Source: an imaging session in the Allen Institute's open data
# The same flash excites many cortical interneurons in a running mouse and suppresses them at rest

Running is usually said to turn up the gain of visual cortex. In a third of the inhibitory neurons imaged in this mouse it changed the sign of the response. While she ran, a flashed grating excited 62% of 466 interneurons. When she stood still, the same grating suppressed 57% and excited only 4%.

That 4%, twenty mostly deep cells, was excited in both states. These cells stood apart once more when the flashes stopped: most sat out a surge in which over half of all the interneurons reached their highest sustained activity of the session. One reading is that a stream of large gratings drives a few interneurons that hold down the rest, and that running supplies enough excitation to break through. The responses are measured, in one session of one mouse. The wiring is a guess.

## The circuit and the experiment

Other work divides the inhibitory neurons of primary visual cortex into a few families. Parvalbumin (PV) cells follow the pooled activity of nearby excitatory neurons and restrain it. Somatostatin (SST) cells respond well to large stimuli and inhibit both excitatory dendrites and other interneurons. VIP cells, common near the surface, are active during running and trade inhibition with SST cells. Lamp5 and Sncg cells make up the remainder.

Here the calcium indicator jGCaMP8s was expressed across all these families in a four-month-old female, so any family name given below is an inference from behaviour and depth. The cells lay in a column 400 µm wide, at eight depths from 40 to 323 µm, spanning layer 1 to roughly the bottom of layer 2/3. Each was imaged about eleven times a second. "Shallow" below means 40–121 µm and "deep" means 240–323 µm.

The mouse was at an early stage of learning to detect visual changes. A stationary grating appeared for 0.25 s every 0.75 s, 4,796 times in an hour. Typically after a dozen flashes it rotated by 90°, and a prompt lick earned water. She licked for only 60 of 284 scored changes (21%), against 5% of comparable repeats. Twenty other changes brought free water. She was a keen runner, moving for 81% of the hour and covering 1.1 km. Her quiet rests came in the second half.

Activity is given as ΔF/F, the percentage by which a cell's fluorescence exceeds a fixed low baseline. A "response" is the change from just before a flash to 0.15–0.33 s after its onset.

## 1. Running reverses the response of a third of the interneurons

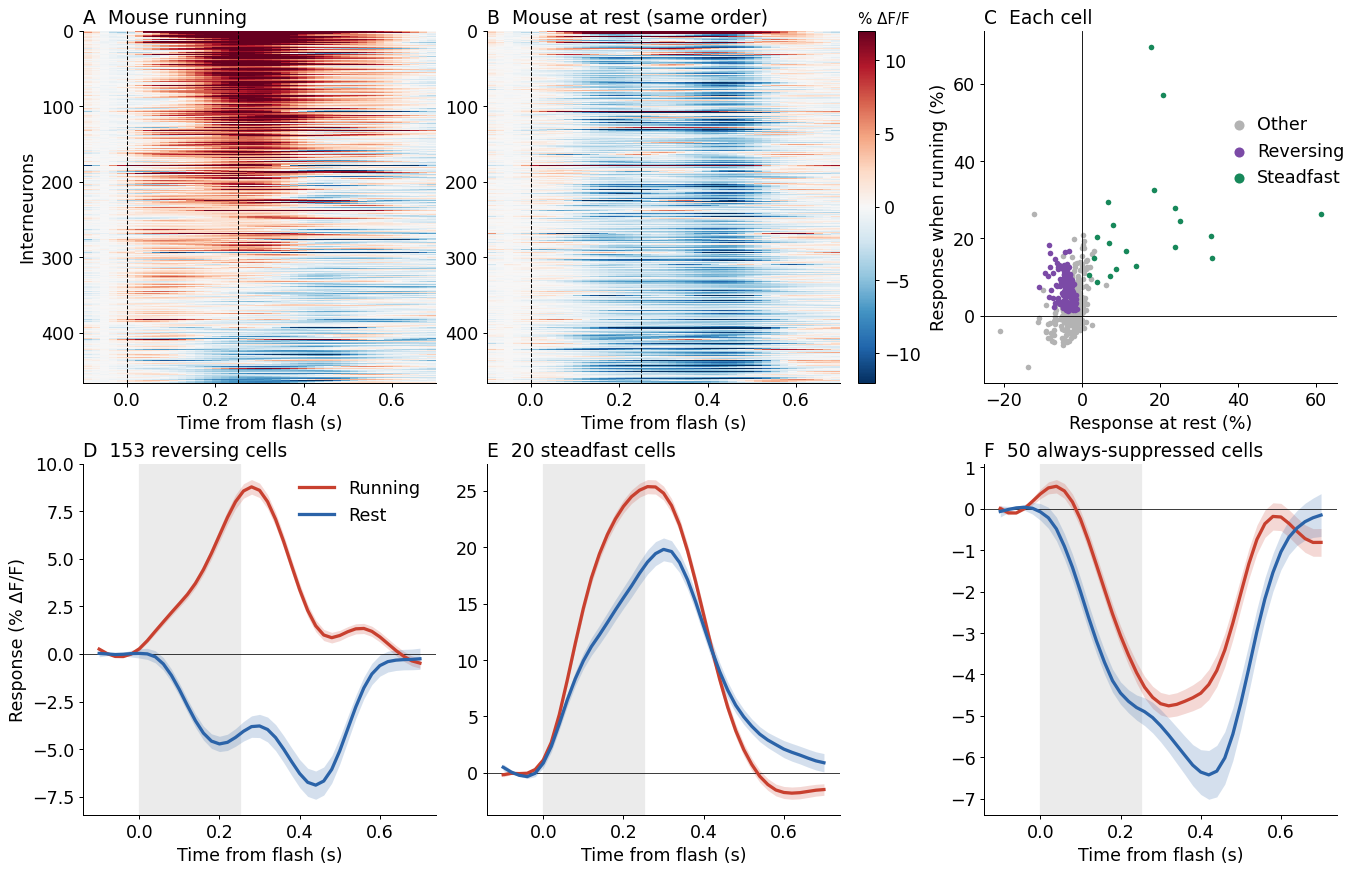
The figure shows responses to repeated gratings, with the flash marked by dashed lines or grey shading. It compares 176 flashes from about 25 rests with 431 flashes seen while running within a minute of those rests.

During running, 287 cells were reliably excited and 61 suppressed. Excitation was commoner among deep cells (77%) than shallow ones (48%). At rest, 264 cells were suppressed and 20 excited, and suppression was about equally common in shallow and deep cells (59% and 54%). In all, 153 cells, or 33%, switched from reliable excitation to reliable suppression. None switched the other way. These reversing cells averaged +6.8% while running and −4.2% at rest. Another 50 cells were suppressed in both states.

The suppression had two troughs, at 0.20 and 0.44 s. They are one flash-length apart, so one may follow the grating's appearance and the other its disappearance. Activity recovered by about 0.6 s. Because the flashes never paused, suppression by the grating cannot be fully told apart from activation in the gap.

Whether the mouse moved mattered more than how fast. Reversing cells already responded by +4.6% at 5–20 cm/s, and by only +7.2% above 50 cm/s. When she stopped, excitation was gone within a second, and suppression then deepened from −1.4% to −4.9% beyond eight seconds. When she stood still but was licking, the response was near zero. The quick loss follows movement, while the slower deepening suggests fading arousal.

Cells identified as reversing in half of the trials reversed in the other half in 156 of 158 cases. The reversal held for all four gratings. The surrounding mesh of inhibitory axons and dendrites, the neuropil, also reversed, but 109 cells still did so with its glow subtracted in full. Spikes inferred from the calcium signal reversed on average too, but reliably in fewer than 20 cells, probably because they capture dips in steady firing poorly.

Such widespread suppression is unexpected. In identified interneurons, PV and SST cells that respond to drifting gratings are almost always excited, VIP and Lamp5 cells are mixed, and only Sncg cells are uniformly suppressed (Bugeon et al., 2022, Nature). The brief, endlessly repeated, full-screen flashes used here may favour inhibition, as familiar images in this task suppress VIP cells (Garrett et al., 2020, eLife). Probably each flash delivers both excitation and suppression, and the animal's state decides which wins.

## 2. Twenty deeper cells respond in either state

The 20 cells excited at rest, called steadfast here, averaged 17% at rest and 23% during running, with a wide spread. Sixteen were deep, while at most two of the 182 shallow cells showed even weak excitation at rest. Fourteen steadfast cells remained reliably excited at rest with no neuropil correction at all. Their responses also show that the grating still reached the cortex during rests, so closed eyes are an unlikely cause of the reversal.

Strong responses to large gratings and scarcity in the uppermost layers fit SST cells, and SST cells are placed to suppress their neighbours. They could do so directly, or by quieting the excitatory neurons that keep other interneurons active.

Two observations limit this reading. First, the steadfast cells became more active with running, so running cannot release the other cells simply by switching them off. It more likely adds excitation. That agrees with earlier findings that running boosts SST responses to large stimuli (Dipoppa et al., 2018, Neuron). Second, flash-to-flash fluctuations gave no firm sign of inhibition. At rest, steadfast and reversing cells were nearly unrelated with neuropil subtracted (correlation 0 to −0.2), and rose and fell together without that correction (+0.75).

## 3. When the flashes end, most interneurons surge

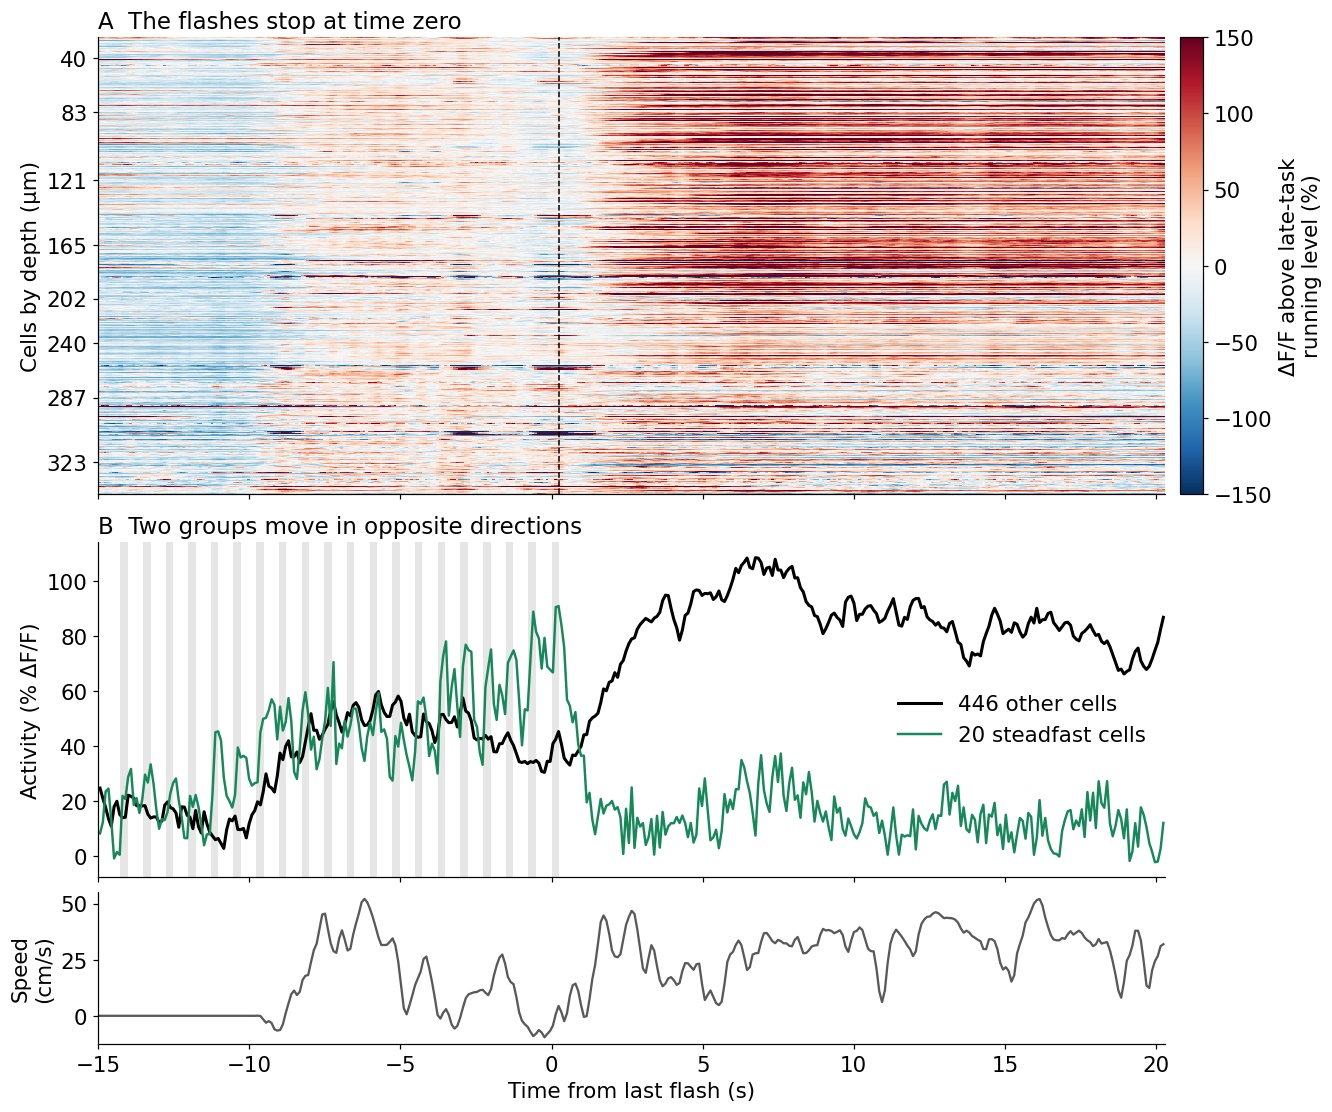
The largest sustained activity of the session came after the last grating. About 1.1 s after that flash began, some 0.3 s after the next was due, activity started to climb. It was halfway up at 2.5 s, peaked near 7 s, and was still high when imaging ended at 20 s.

From 3 to 20 s, the population averaged 84% ΔF/F. It had averaged 36% during running in the last ten minutes of the task, and never exceeded 56% in any equally long stretch of the hour. In this one interval 251 cells (54%) set their record for the session, including 66% of shallow cells and 34% of deep ones. Cells that responded least to flashes during running tended to surge most (rank correlation −0.35).

The steadfast cells went the other way, from 45% to 14%. Seventeen of the 20 fell, against 18% of the other cells. The fall is uncertain because the neuropil around them brightened. With no correction their average stayed level, and 8 of the 20 fell, against 7% of the others.

The mouse had ended a rest ten seconds earlier and broke into a run as the surge began. That may explain part of it, since a run after a long rest a minute before had lifted the population to 63% for five seconds. But none of 84 earlier starts in the second half-hour matched the surge, and she averaged 30 cm/s, slower than her late-task running at 47 cm/s. Stray screen light would not build over seconds.

The seconds before the first flash showed a weaker version of the pattern. The population stood at 40%, against 26% during running in the first two minutes of flashes, though it kept sinking for minutes and may partly have been settling. The cells most elevated then tended to be those that surged an hour later (rank correlation 0.48).

Pairs of cells that fluctuated together in these 36 s without flashes also tended to share trial-to-trial variation during the task. The two patterns correlated at 0.66, against 0.75 for equally short samples of the task itself. Some of this is probably movement of the brain as she ran: without two motion-like signals the match was 0.45. Shared inputs may explain the remainder.

VIP cells in trained mice are known to ramp up when a single familiar image is omitted (Garrett et al., 2020). The surge may be that ramp left to run its course, as stimulus-driven inhibition is withdrawn, though it involves more cells than VIP cells alone could plausibly supply. If so, even cells that are excited by each flash are held down by the stream of flashes. But this happened once, and what the screen showed afterwards is not documented. Surprise or a change in brightness could have contributed.

## 4. A shallow minority fills in during long rests

Running raised the ongoing activity of 373 cells (80%). In the second half-hour the population averaged 35% during running and 13% at rest.

Thirty-seven cells (8%) did the opposite, and 30 of them lay at 165 µm or above. They did not simply switch on at a stop. They averaged 27% during running and 28% in the first two seconds of rest, then 53% at four to eight seconds and 83% beyond that. They climbed in nearly every long stop, and stayed lowest in the three during which the mouse kept licking. Rest therefore seems to hand inhibition in the upper layers to a different, smaller set of cells over about ten seconds.

Some Lamp5 neurogliaform cells and one type of layer 1 VIP cell are known to prefer quiet states (Bugeon et al., 2022), which makes them candidates. Yet 33 of these 37 cells also rose after the last flash, while the mouse was running. They are therefore not pure reporters of low arousal. A guess is that they are held down by inhibition that needs both running and gratings.

Drinking was different again. When the mouse stopped for water, 76% of cells dropped and 8% rose. The population fell by 14 percentage points, against 5 points at stops without licking that began from the same speed, or 8 points at those lasting at least 1.5 s. Reward consumption was a deeper lull than merely halting.

## 5. The change signal grows while the mouse gives up

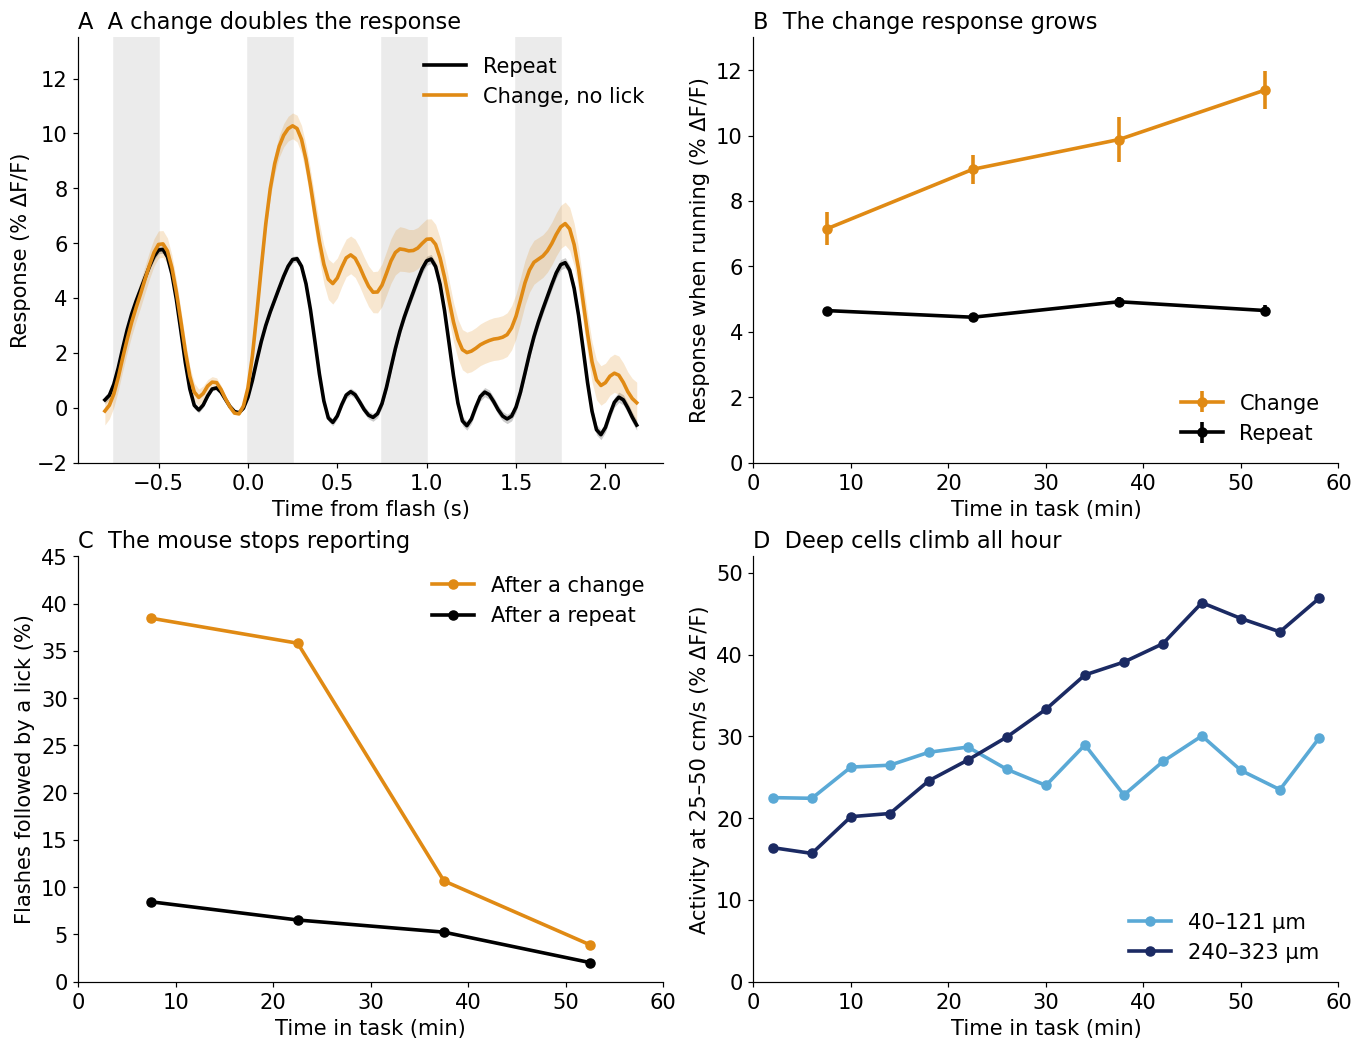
A new orientation doubled the population response, from 4.6% to 9.6%, in 79 changes through which the mouse kept running and did not lick (panel A). It enhanced 54% of cells and reduced 6%. Adaptation was nearly complete after one exposure: the next flash, riding on leftover activity, peaked close to the level of a long-repeated grating. Steadfast cells took one flash longer, responding by 31%, 26% and 19% to the first three. The probable cause is orientation-specific adaptation in the excitatory neurons that feed these cells, so that a rotation recruits fresh inputs.

Over the hour, the response to repeats stayed between 4.4% and 4.9%. The response to changes rose through the four quarters, from 7.1% to 9.0%, 9.9% and 11.4% (panel B). Meanwhile the mouse's success fell from 38% to 36%, 11% and 4% (panel C). She ran faster later on, which explains up to half of the growth: at 25–50 cm/s the change response rose from 7.5% to 9.6%.

Her failures were not failures of this circuit to register the change. The population's first third of a second distinguished a change from the preceding repeat in 94% of held-out flashes, against 51% with shuffled labels. It was still 92% accurate in the last twenty minutes, when she reported 3 of 104 changes. Reported and missed changes evoked the same mean response during running in the first forty minutes, 7.9% each, although the earliest part was about one point larger before a lick.

The information even reached her legs. After changes that drew no lick she briefly slowed by 7.3 cm/s, compared with 1.6 cm/s after repeats. What faded was probably the motivation to lick, or a still fragile link between change and water. The rest of the signal's growth could reflect exposure to the gratings or the shift in her state.

## 6. Deep interneurons climb all hour

Underneath the flash responses, deep cells grew steadily brighter (panel D above). At matched running speed, their ongoing level rose from 17% in the first quarter-hour to 45% in the last. Shallow cells went only from 23% to 26%. Neuropil subtraction magnifies these figures: raw brightness rose by 12% and 2.5%. A steady climb appeared in 73% of deep cells and 19% of shallow ones, and just 5% of all cells steadily declined.

Bleaching would dim the cells, and the focal planes moved by less than 1 µm. The climbing cells brightened more than their surrounding neuropil, and the population's responses to repeats did not scale up as they would with a simple optical gain. The climb was also separate from the growing change signal, which was about as strong in cells that did not climb.

A slow build-up of inhibition in lower layer 2/3 could be a form of habituation, or could accompany waning thirst. Time, water drunk and disengagement all advanced together, so they cannot be separated. The climbing cells also brightened during pauses, which leaves open a slow rise in resting calcium without extra spikes.

## 7. The population favours one of two gratings with the same orientation

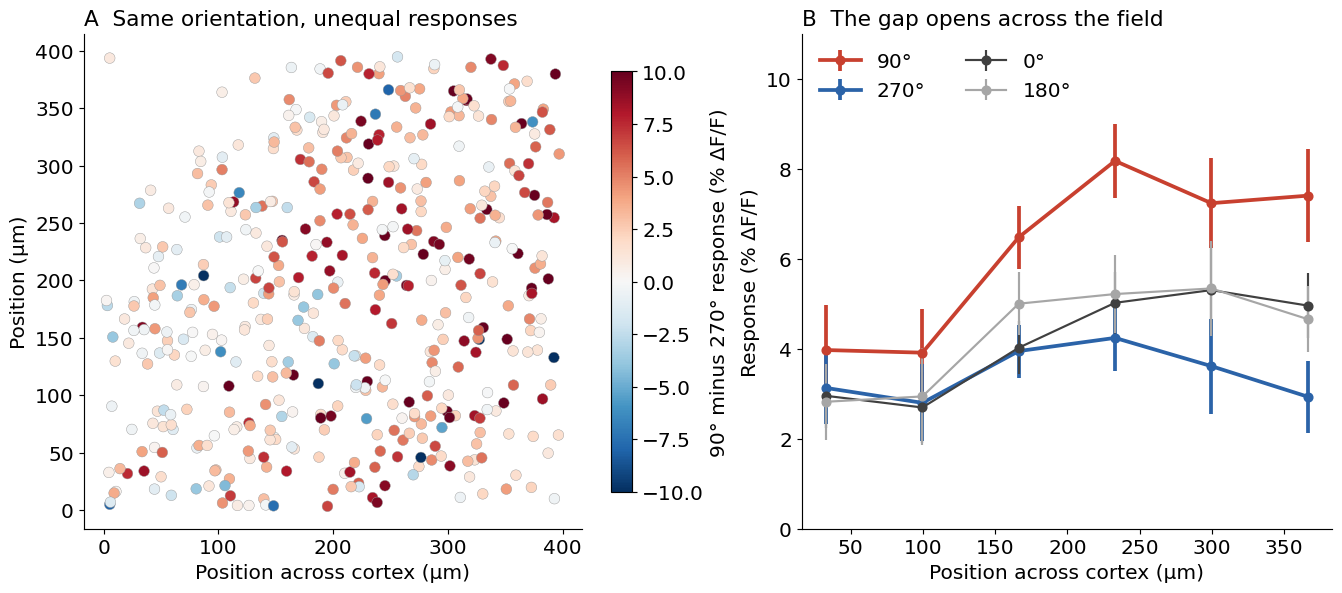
The four gratings were set at 0°, 90°, 180° and 270°. Because they did not drift, the 90° and 270° gratings had the same orientation and presumably differed only in where their light and dark stripes fell. Interneurons pool many inputs and might be expected to ignore this.

Instead, more cells distinguished 90° from 270° (48%) than distinguished one orientation from the other (30%). They also agreed with each other: 202 of the 224 selective cells preferred 90°. During running, the population responded by 6.4% to that grating and 3.5% to its twin. The 0° and 180° pair drew nearly equal mean responses, 4.3% and 4.5%, and only 18% of cells told them apart.

The bias changed across the cortex. In the third of the field at one side, where responses were weaker overall, 22% of cells preferred 90°. In the opposite third, 55% did. Most of the bias survived full subtraction of neuropil.

The likely reason is that this small patch of cortex views a part of the screen about as wide as a stripe or two. Neighbouring cells would then see the same light or dark bar, and pooling over neighbours would preserve stripe position while averaging away orientation. Mouse visual cortex is known to contain patches biased to light or to dark (Tring et al., 2022, Nature Communications), which could add to this. Receptive fields were not mapped here, so the explanation is untested.

The mouse also reported changes to 90° most often: 35%, against 23% for 180°, 18% for 270° and 7% for 0°. The match is only partial, since the grating she reported least was not the one that drove these cells least.

## What the session adds

Many of these interneurons had no fixed visual response. Its sign depended on whether the mouse was running, its size on what had just been shown and probably on where the stripes fell, and its baseline on depth and time in the session. Whether she reported a change mattered little to the response that it evoked.

The reversal is the firmest result, since it recurred over hundreds of flashes. The surge is the most striking and the least replicated. Excitatory neurons, pupil size and eye position were not measured here, so arousal is inferred and the effect on cortical output remains unknown. The proposed circuit does make a testable prediction: the steadfast cells should express somatostatin, and silencing them should remove the suppression at rest.

